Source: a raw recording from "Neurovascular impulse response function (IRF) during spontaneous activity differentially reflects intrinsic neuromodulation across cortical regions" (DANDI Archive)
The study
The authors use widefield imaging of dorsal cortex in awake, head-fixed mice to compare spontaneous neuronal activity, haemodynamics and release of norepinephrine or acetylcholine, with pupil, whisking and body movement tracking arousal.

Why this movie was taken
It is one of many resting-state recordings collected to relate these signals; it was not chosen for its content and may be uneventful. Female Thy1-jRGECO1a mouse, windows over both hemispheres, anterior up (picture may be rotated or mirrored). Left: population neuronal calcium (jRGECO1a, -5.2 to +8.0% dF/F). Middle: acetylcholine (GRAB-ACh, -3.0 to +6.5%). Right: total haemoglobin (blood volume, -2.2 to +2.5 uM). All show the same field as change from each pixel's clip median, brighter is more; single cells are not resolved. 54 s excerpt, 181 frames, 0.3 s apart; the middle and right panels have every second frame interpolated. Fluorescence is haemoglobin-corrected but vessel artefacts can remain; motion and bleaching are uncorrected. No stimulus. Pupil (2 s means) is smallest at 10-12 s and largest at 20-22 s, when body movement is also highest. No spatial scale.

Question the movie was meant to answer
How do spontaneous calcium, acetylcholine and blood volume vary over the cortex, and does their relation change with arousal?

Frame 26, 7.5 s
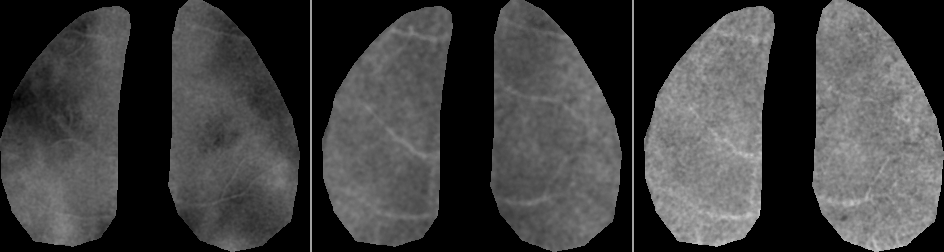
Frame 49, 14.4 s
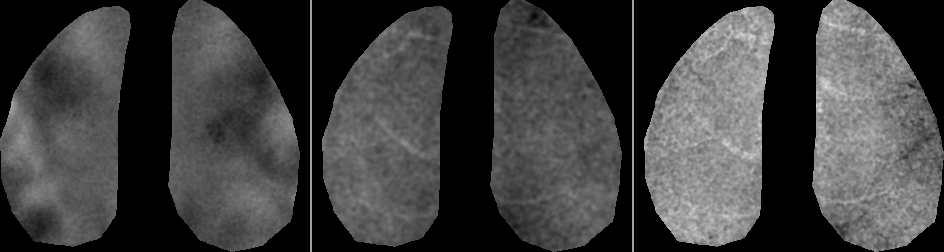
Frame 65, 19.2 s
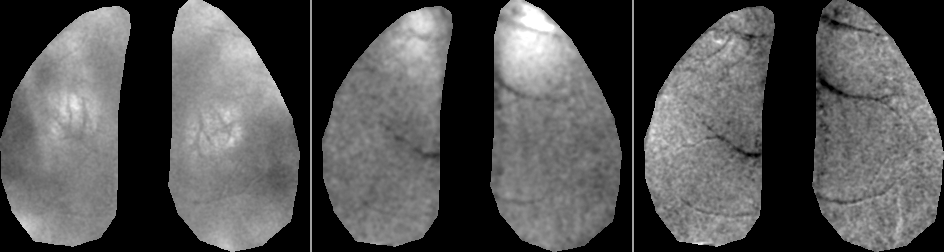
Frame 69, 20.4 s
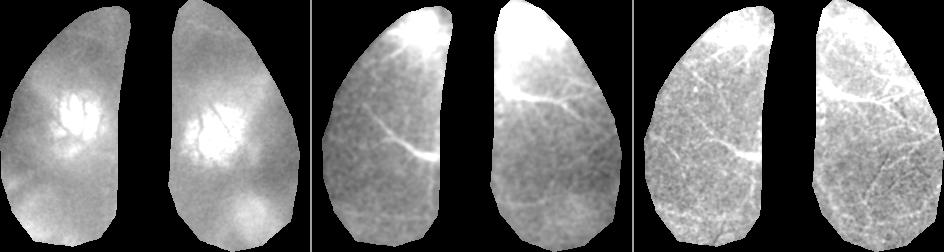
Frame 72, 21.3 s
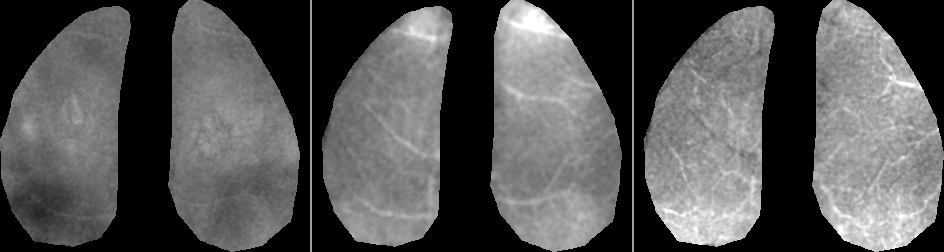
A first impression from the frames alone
Local blood-volume loss follows a local calcium silence. Seen: at 12.3 s far-lateral pyramidal populations in this hemisphere are deeply quiet while their partner is active. At 13.8-15.3 s, about 1.5-3 s later, lateral tissue and its branching vessels here are low in blood volume, while most cortex is raised; traces remain at 18.3 s. A weaker possible repeat: anterolateral calcium is low here at 1.5 s and lateral blood volume is low at 3.0 s. Known: vessels usually follow local activity by about a second or more. Inference: loss of local firing may be followed by regional constriction or lost dilation, a spatially specific coupling that the notes' picture of diffuse blood volume misses. Against generality: the opposite far-lateral quiet at 37.5 s has no evident counterpart by 39.0 s.

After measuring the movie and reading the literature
Blood volume lags locally when nearby neurons quieten
When nerve cells on the outer edge of one side of a resting mouse's cortex went briefly quiet, blood volume there stayed low for about three seconds while it rose elsewhere, much as ordinary coupling of local blood supply to local activity predicts.

What could not be tested comes first: there is no vessel diameter, perturbation or full-length run here, so the cause of this event is inferred, not shown.

At rest, the two halves of the mouse cortex do not always fall quiet together. At 12.3-12.6 s the far-lateral cortex on the right became deeply quiet (-3.5 then -4.9% dF/F), while its left partner was active for one frame and then low too. From 13.2 to 15.0 s that right-hand territory held 0.55-0.73 uM less haemoglobin than the cortical mean, the four lowest values of the clip, while the left stayed near the mean. The deficit lies in tissue and vessels and extends well inside the edge. The first reader's observation is right.

Its details change the meaning. The deficit began by 12.0 s, after an earlier low at 10.2 s. Blood volume fell over 11.4-13.2 s, about half of the fall shared with the whole cortex, and then failed to rise with the rest. Constriction and lost dilation cannot be told apart.

Is this a special coupling to silence? It looks like the usual one. Local haemoglobin follows local calcium by about 1.2 s in the main movie and in five of five others, far above a permuted-place control. Counting independent times, haemoglobin was below its median after 13 of 13 local lows here and 21 of 28 in the other movies, and above it after 7 of 8 and 48 of 54 local highs. Lows are thus a less reliable predictor elsewhere; one movie is near chance (5 of 9) and another offers one event. At the event site, the tile's own calcium predicts its blood volume better than that of any of the other 76 tiles, even with the event removed r = 0.54, and predicted and observed maps match at 0.84.

Some measurements go against this reading. The dip is deeper than linear prediction (-0.48 against -0.18 to -0.36 uM), though within 1.7 residual SD, and it starts early. A right-side low at 38.4 s and brief left lows show little or no dip. Without mean subtraction coupling is weaker and peaks at 0-0.6 s, so the rule concerns local deviations. Median and mean subtraction shape the apparent depth but cannot create the place-specific lag.

The study's record is itself built on a calcium-to-haemoglobin impulse response. The nearest paper opened used a 1.5 s lag in the same mouse line and described coupling consistent with linear convolution. The source paper could not be read. What remains is one clear example of known physiology, in one animal.

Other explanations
1. Independent vasomotion, a supply-territory fluctuation, or a whole-cortex rise that left this region out (about 11%; may add to the depth and early start). For: deficit present by 12.0 s, vessel pixels slightly deeper, dip deeper than predicted. Against: tile-permutation, circular-shift and other-tile controls.

2. Active local constriction during silence beyond linear coupling (about 5%). For: deeper than predicted; a real fall at 11.4-13.2 s. Against: excess within residual scatter, about half the fall is shared by the whole cortex. Untested, as no diameter is measured.

3. Motion, focus or edge artefact (about 3%). For: deepest at the edge, falling from -0.75 to -0.50 uM inward. Vessel-scale components explain a fifth (-0.59 becomes -0.47 uM). Against: most of it remains, and it recovers in seconds. Raw-frame motion could not be tested.

4. Haemoglobin-correction leakage into calcium (about 1%). Against: local coupling in the main movie is near zero at lag 0 and peaks 1.2 s later, and the calcium low is much briefer. In other5 and other6 lag-0 correlation is not small, so leakage or slow shared signal is not excluded there.

5. Arousal: pupil is smallest at 10-12 s (record). It may affect the whole-cortex level but does not by itself explain a one-sided dip.

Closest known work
Nearest opened: PMC10592480 (passages). Awake Thy1-jRGECO1a mice, pan-cortical calcium and total haemoglobin, 1.5 s lag, strong positive coupling in almost all regions, described as mathematically consistent with linear convolution with a haemodynamic response function. Same indicator, signals and similar lag. It stresses correlation states and increases in activity; one-sided lows were not seen in the passages read. Left as new: only a count of local lows and one clear example, both expected from that linear picture.

PMC6284571 (opened): calcium coactivations become spatially similar haemodynamic patterns, less faithfully when activity is weak or vascular signal is strong, which may bear on the imperfect counts after lows.

PMC12342811 (passages): human fMRI deactivation goes with reduced firing. Same direction; differs in species, task and signal.

PMC7758068 (passages): bilateral haemoglobin and neural signals across sleep and wake; no one-sided lows seen in the passages.

PMC11177117 (passages): imaging system.

PMC4748280 (abstract only): negative optical responses with reduced blood flow in cat visual cortex, related to both inhibition and excitation.

Not available: PMC4988587, PMC5187739. Ma et al. 2016, on resting haemodynamics coupled to excitatory neurons, was seen only as a reference title.

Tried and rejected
- Edge, defocus: not sufficient; persists 20-40 px inside the mask, though deepest at the edge.
- Vessel-scale motion: removes a fifth of the dip.
- Interpolated frames: excluded.
- Display clipping: 48% of the right region's calcium pixels are at or near black at 12.6 s, so the low is underestimated and the prediction may be somewhat shallow.
- Processing: each pixel's clip median is subtracted, so levels are relative to 54 s, not a true baseline; smoothing (0.8-1.5 px) is far smaller than the region. Subtracting the cortical mean makes a region that merely stays flat look low when the rest rises, and this did contribute at 13.8-15 s; it cannot create place-specific lagged coupling, since permuted tiles give at most 0.11. Sampling every 0.3 and 0.6 s limits lag precision to about 0.6 s. The excerpt holds one such event.
- Pseudo-replication: a check counted tiles as events and its standard errors are optimistic; collapsed in time, 43 main lows become 13 clusters and 20 in other5 become 1. The earlier '3 of 5 movies clear' is withdrawn.
- 37.5 s as a counterexample: too brief to be strong. 38.4 s on the right is a better one and is reported as against.

